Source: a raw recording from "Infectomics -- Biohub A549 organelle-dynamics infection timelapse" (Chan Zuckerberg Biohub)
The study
Live A549 human lung adenocarcinoma cells carrying fluorescent reporters were filmed on Mantis, a combined label-free and light-sheet microscope, either uninfected or infected with dengue or Zika virus (each MOI 5), with 81 fields per condition.

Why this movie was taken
It is one of many fields from well B2, the uninfected control (no virus or vehicle added), and was not chosen for what it shows, so it may be uneventful. Left panel: fluorescence, green = CAAX-mScarlet (plasma membrane), magenta = H2B-IFP (nucleus). Right panel: label-free phase of the same field, one plane. No channel reports infection. 11 frames, 120 min apart, from 5 h to 25 h after the other wells were infected (taking the archive's hours post perturbation as the first frame); 0.260 µm per pixel. Fluorescence is a projection that may not span the full cell depth, reduced in size, at gamma 0.7 with fixed contrast; the brightest parts can saturate. Bleaching, drift and focus were not corrected. Fields of one well can overlap, so they are not independent replicates.

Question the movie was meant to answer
The record states no specific question; as a control, how do the membrane, nuclei and label-free appearance of uninfected cells behave over these 20 h, for comparison with the infected wells?

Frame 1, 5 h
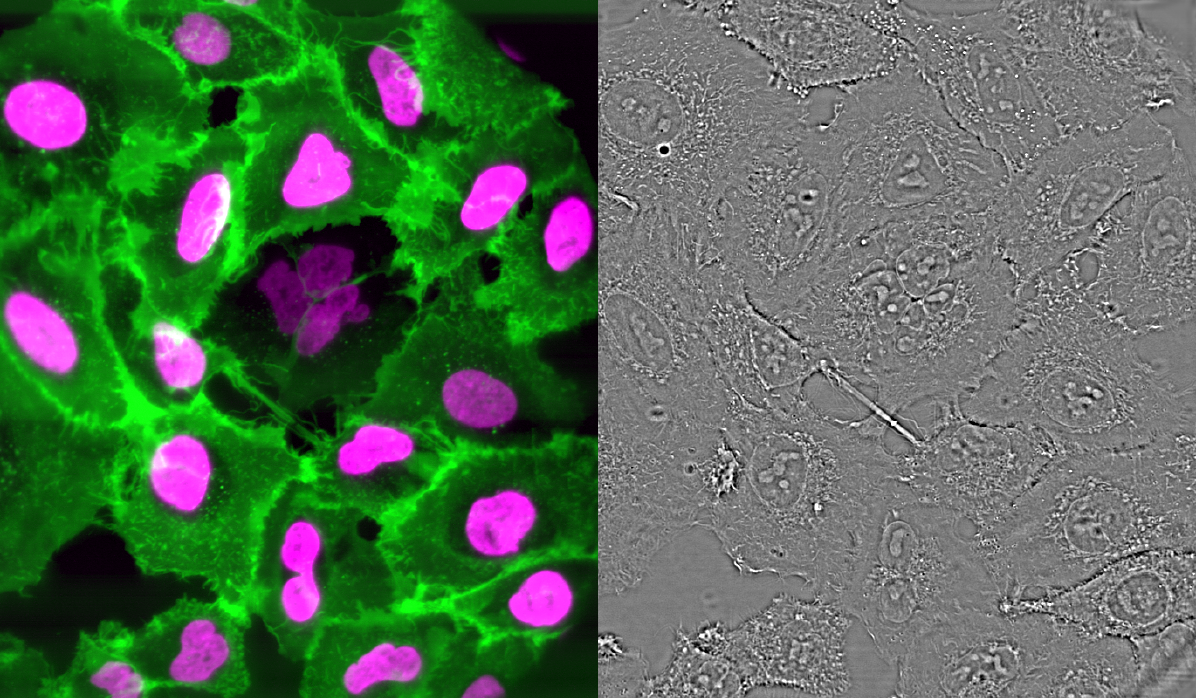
These are A549 cells, a lung adenocarcinoma line that spreads as a flat epithelial-like sheet, joins neighbours at their edges, and keeps crawling and dividing. The lipid-anchored CAAX-mScarlet marks the inner face of the plasma membrane, so it reads brightest where membrane is folded, ruffled or overlapped with a neighbour's. H2B-IFP sits in nucleosomes and follows chromatin; phase adds nucleoli and cytoplasmic granules from refractive index. With no virus added, this well gives the baseline of motility, division and spontaneous death against which infected cells can be judged.

At 5 h the sheet is nearly confluent and appears healthy. Cells are well spread, with spiky, filopodia-rich borders, a few gaps still open and distinct nucleoli. No separate mitotic chromosomes are evident, but H2B saturates in most nuclei, which could hide early condensation; one at lower right is lumpy and mottled, perhaps in prophase. The central "hole" in the membrane signal is cell-covered: phase shows granular cytoplasm and clustered nuclei. Both reporters are weak there, and thin membrane strands part the nuclei into three territories, so it is probably a group of weak expressers meeting, though one multinucleate cell is possible. Another cell below has a two-lobed or paired nucleus, and the triangular nucleus above the group carries a small H2B-positive lobe on its edge. Nuclear abnormality is therefore present without infection.

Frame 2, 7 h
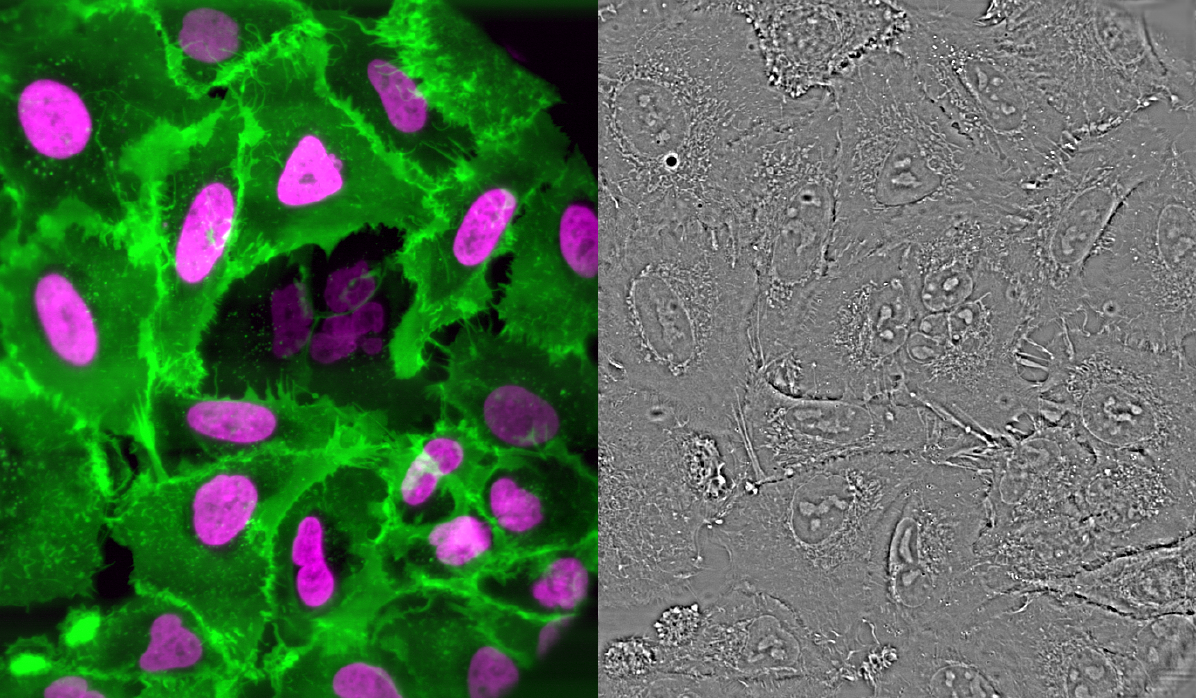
The sheet is remodelling by crawling and spreading, and several gaps between cells have closed as their borders advance. The clearest mover is the cell left of and below the weakly expressing group: at 5 h a bundle of thin processes ran ahead of it, and it has now slid along that path and spread under the group. Its nucleus has stretched along the same axis, probably by cytoskeletal pulling as the cell flattens.

On the lower right a cell has probably divided within the 2 h gap. Its large, mottled nucleus of about 290 µm² has given way to two smaller ones of about 160 and 180 µm² lying close together, their edges still lumpy, as nuclei look soon after reassembly. No mitotic figure was caught, so a neighbour moving in is not excluded.

The weak expressers keep their nuclei in a cluster, and the strands moved with them, now following the clefts between nuclei. The paired nucleus below is still joined, so a lobed nucleus is likelier than late telophase. Granular, membrane-rich bodies without H2B at the lower left are probably shed fragments; no nucleus is seen condensing or breaking up.

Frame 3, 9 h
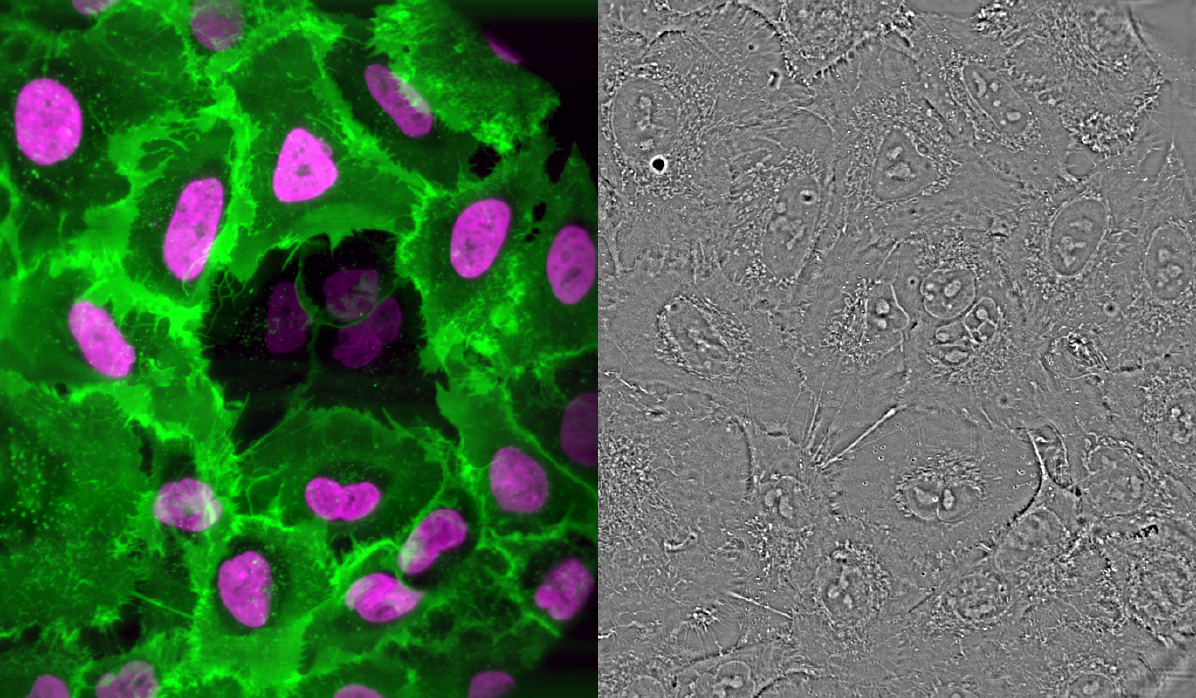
The sheet is exchanging neighbours by crawling. The cell with the paired nucleus has probably moved up and turned about a quarter circle, spreading a broad, Rac/Arp2/3-type lamella to the edge of the dim central region. The flattened cell that had slid in there appears to have backed away, down and left. Straight thin fibres near the contested border could be retraction fibres, although identities are inferred across 2 h. The paired nucleus is still joined, with one perinuclear granule field around both lobes, so a lobed interphase nucleus is now well supported.

The two probable daughter nuclei at lower right have moved apart. One is drawn to a point and the other carries a faint H2B tail, each facing its sister. Such beaks suggest that chromatin still tethers them, as in a chromatin bridge left by incomplete chromosome separation.

The strands within the weakly expressing group now form a clear Y that separates three nuclear territories. They look like borders where three weak expressers meet, perhaps sister cells sharing low reporter expression; a multinucleate cell with overlying processes remains possible.

The left gap has closed while small gaps opened at upper right. The membrane-rich bodies are gone, detached or cleared. No condensed or dying nucleus is evident.

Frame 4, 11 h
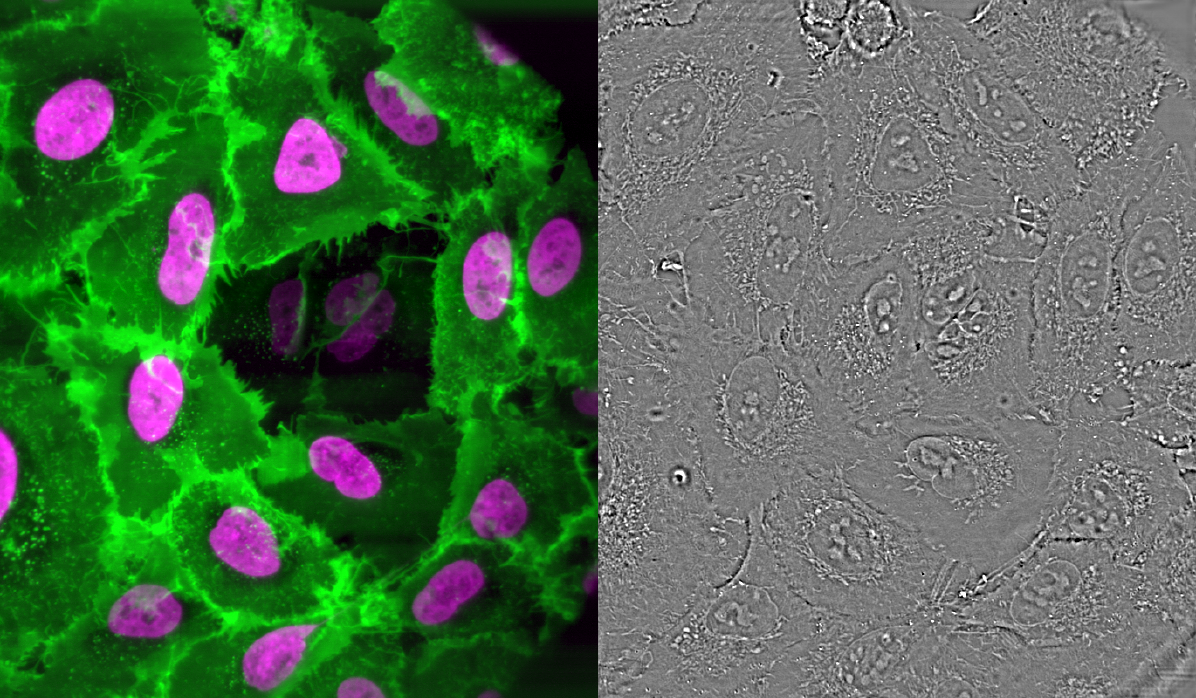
Division is under way at the top edge. Where a flat interphase nucleus lay at 9 h, phase shows two rounded, refractile cell bodies pressed together, and each holds a small, compact H2B mass, the two about 11 µm apart. This fits late anaphase or telophase; the H2B is dim, perhaps because rounded cells rise beyond the projection depth.

At lower right an H2B thread now joins two interphase nuclei across about 50 µm, each nucleus drawn to a point where the thread leaves it. This is a chromatin bridge: the sisters' chromosomes did not fully separate, and migration is pulling the link out between them. A fused or entangled chromosome could cause it; the reporter cannot say which.

The weakly expressing group hardly moves while its neighbours rearrange. The cell on its left has probably shifted right and down, a broad, spiky lamella now facing the group. The lobed-nucleus cell has tilted its nucleus, with granules and CAAX puncta, probably endomembrane vesicles, mainly on one side, which suggests repolarisation. The strand beside the left dim nucleus has pulled farther from the other two, and that nucleus has its own granule field, which favours separate cells; the right-hand pair remains unresolved. The upper-right gaps have largely closed.

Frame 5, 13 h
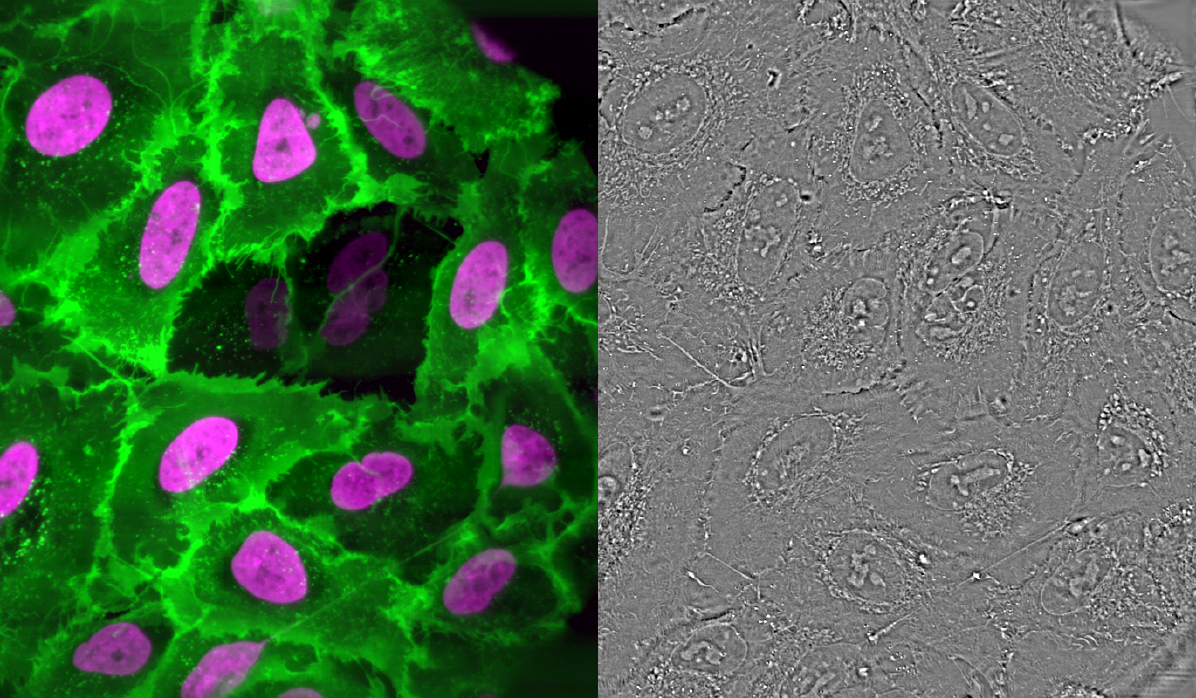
The brightest mover is advancing along the underside of the weakly expressing group. The spiky-lamella cell has shifted its nucleus nearly one nuclear length right and down, tilted it, and spread a broad lamella between that group and the lobed-nucleus cell. Straight fibres lie behind it, probably retraction fibres still anchored to the substrate. The lobed-nucleus cell has probably been partly overlapped; its nucleus has rotated again with its lobes joined, so it is turning rather than completing division.

The two bridged sisters have crawled farther apart, and the H2B thread between them has lengthened to about 80 µm without breaking. In other human cells, bridges commonly last for hours into interphase and lengthen as the sisters migrate [PMC7347108].

Within the dim group, the left nucleus keeps its own CAAX puncta and a membrane border. The right-hand nuclei have rearranged into an upper nucleus and a lower lobed one, with a strand crossing obliquely between them. This favours separate cells there too, though a binucleate cell remains possible.

The small H2B-positive lobe that sat on the triangular nucleus since 5 h now stands clear as a separate body, probably a micronucleus that budded off or had lain against the nucleus. At the top edge the rounded bodies have gone and one smooth, dim nucleus is partly in view, probably a respread daughter.

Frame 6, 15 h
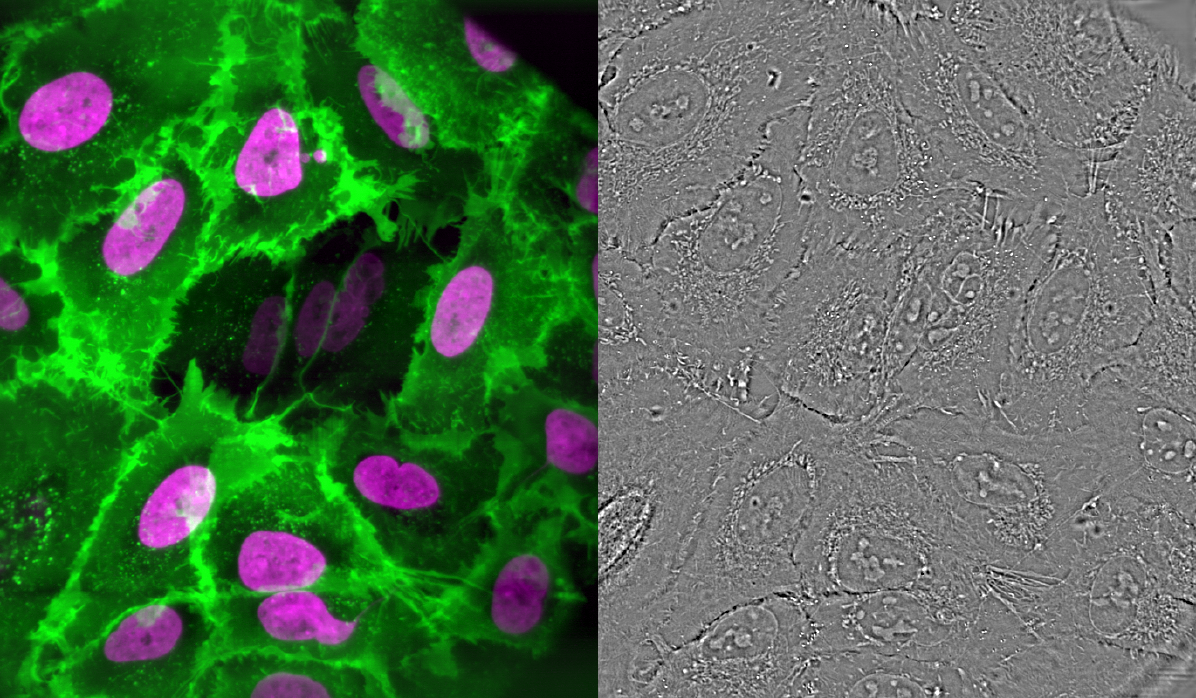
Neighbours are now sliding over one another: CAAX-rich sheets cover parts of several nuclei, where two cells' membranes probably stack. In transformed lines such as A549, weakened contact inhibition permits such overlap.

The spiky-lamella cell has lost ground. Its nucleus moved down and left, its broad front under the weak group shrank to a pointed protrusion, and the cell below appears to have sent a lamella across its nucleus. At lower right, two nuclei have probably shifted rightward, with straight fibres behind them that look like retraction fibres. The chromatin bridge still joins its two sister nuclei, now faint along its middle and about 70 µm long, and one nucleus is drawn out into a tapering neck where the thread begins.

In the weak group, two strands now run between three nuclei and on to the group's lower edge, as cell borders would, which strengthens the case for separate cells. The notched nucleus remains joined. Two probable micronuclei now lie beside the triangular nucleus, a small one close to it and a brighter one farther out.

At the left edge, a bright nucleus is missing; only faint H2B lies among CAAX puncta, where phase shows a sharp-edged, coarse oval. Migration, rounding beyond the projection depth, or injury could explain this. No mitotic figure is clear.

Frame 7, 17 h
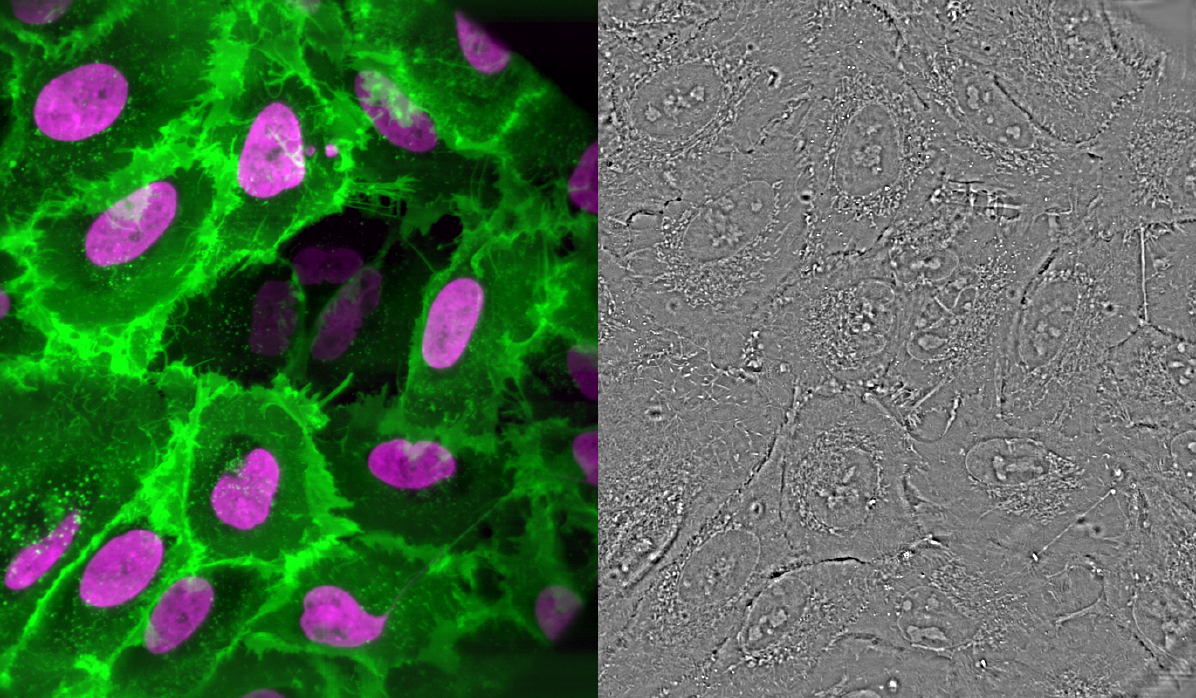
The cells below the weak group have continued to jostle for position, and one has overtaken its neighbour. The cell that had spread a lamella over the spiky cell's nucleus has probably moved up and left, and now faces the weak group with its own spiky rim, while the spiky cell appears to have been displaced down and left. The advancing cell's nucleus has become indented, with CAAX puncta clustered in and over the notch. Centrosome-associated Golgi and recycling endosomes often sit in such a pocket, so this may be their position here.

The chromatin bridge is still unbroken some 10 h or more after its division. One sister nucleus has reached the field edge, and the thread now bends to meet it.

In the weak group, the middle nucleus has shifted up and turned crosswise, two-lobed, while the strands flanking it have converged below into a membrane wedge. Each nucleus thus moves within its own territory, further favouring three cells.

A bright, narrow H2B nucleus now lies among the left-edge puncta, so its earlier absence was more likely displacement or depth than fatal injury. Both probable micronuclei persist; no mitotic figure is visible.

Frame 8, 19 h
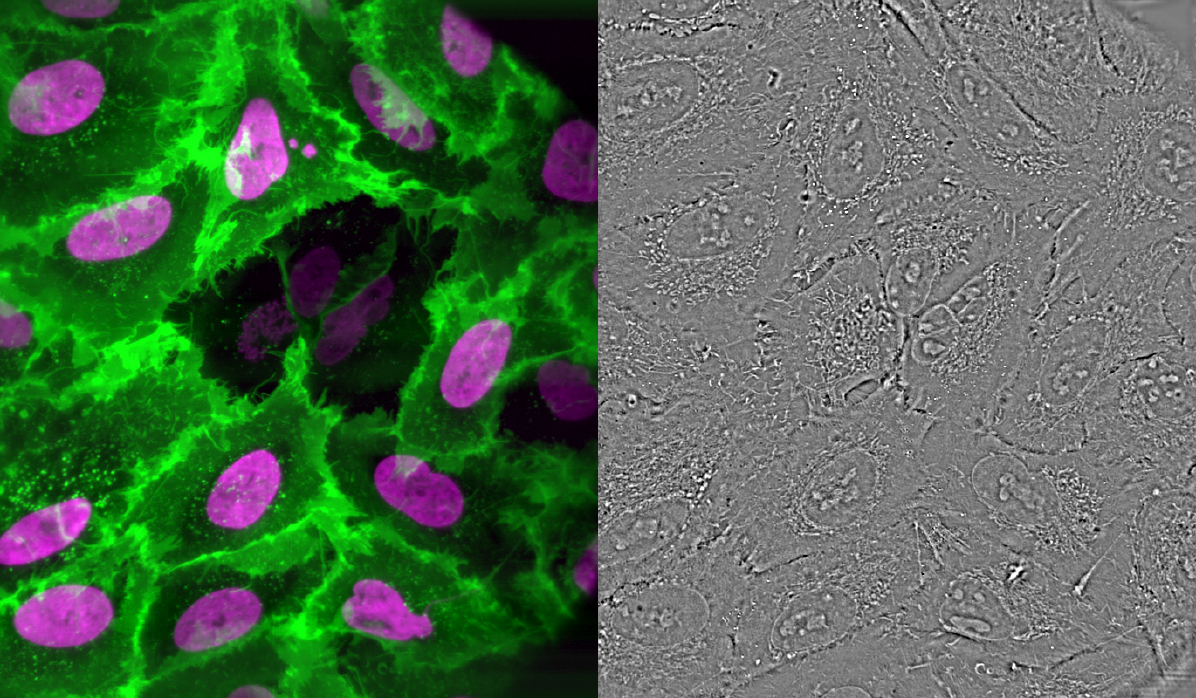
The left cell of the weak group is entering mitosis. Its smooth H2B has resolved into a cluster of separate threads in an open arc, and phase no longer shows its nuclear outline or nucleoli, while granules crowd the area. That fits late prophase or prometaphase, when condensin compacts the chromosomes, Cdk1 activity dismantles nucleoli and the envelope breaks down. Apoptotic chromatin would more likely form smooth, dense lumps. The cell has not clearly rounded up.

Its two neighbours keep smooth H2B and intact nucleoli. Nuclei sharing cytoplasm usually enter mitosis together, so this asynchrony argues strongly that the left cell is separate, and against one multinucleate cell.

At lower right one bridged sister has left the field. The chromatin thread on the remaining nucleus is now thicker and kinked near its base but barely detectable farther out, as if part has gone slack while the rest is stretched thin; a break cannot be excluded.

The advancing cell below the group has pushed a spiky protrusion up to the group's border. Its nucleus has lost the notch and its puncta have dispersed, so the indentation was transient. The probable micronuclei persist as two bodies.

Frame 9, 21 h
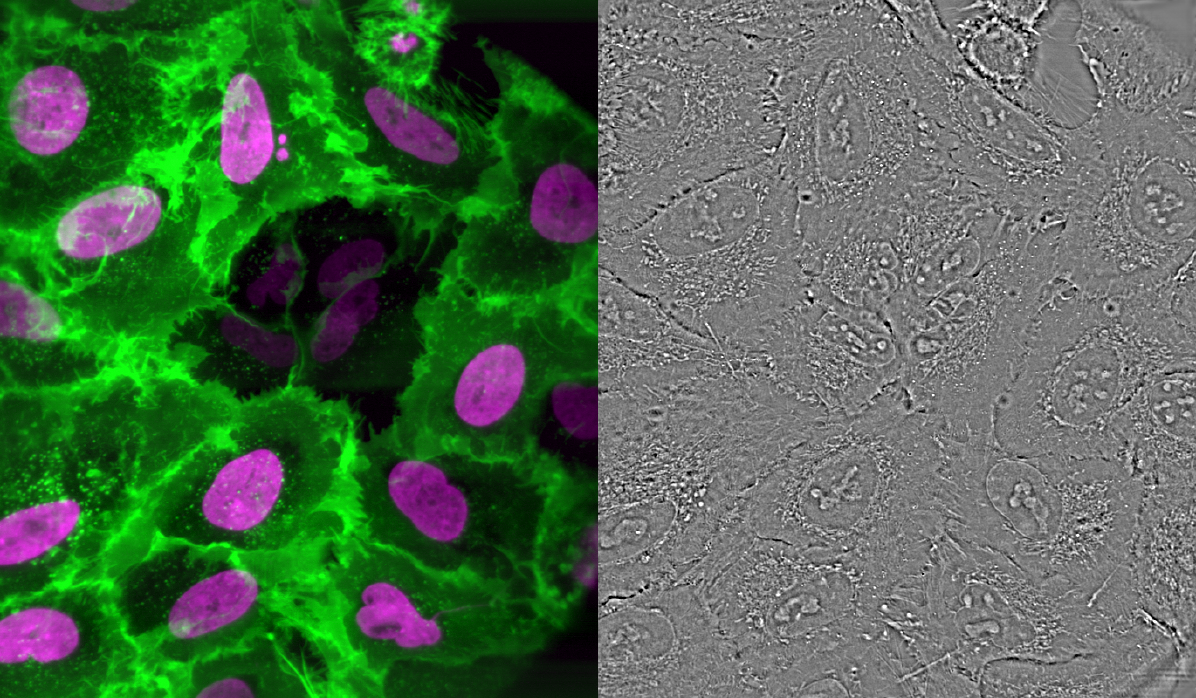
The left weak expresser has completed mitosis. Where one cell held condensed chromosomes, two dim H2B nuclei now lie on the same side of its old border, with a new CAAX strand between them. Phase shows nucleoli in both, so the chromosomes have probably decondensed and ribosomal RNA transcription resumed; separation and exit happened unseen within 2 h. The lower nucleus is smooth, the upper one notched and lobed, perhaps from uneven envelope reassembly or missegregation, though late refolding is possible. Final abscission cannot be judged. Both daughters remain weak expressers, so low reporter levels can pass through division, supporting a shared lineage for this group.

At the top edge, the cell whose flat nucleus lay nearby is probably finishing division. Two compact H2B masses lie about 10 µm apart, the outer one cut by the field edge, and phase shows two rounded bodies meeting at a cleft, which fits late anaphase or telophase. A gap crossed by straight, probable retraction fibres has opened where the cell drew in.

The chromatin bridge at lower right has probably broken: only a bent tail of about 20 µm still leaves the remaining nucleus, although its partner is out of view. The two probable micronuclei persist.

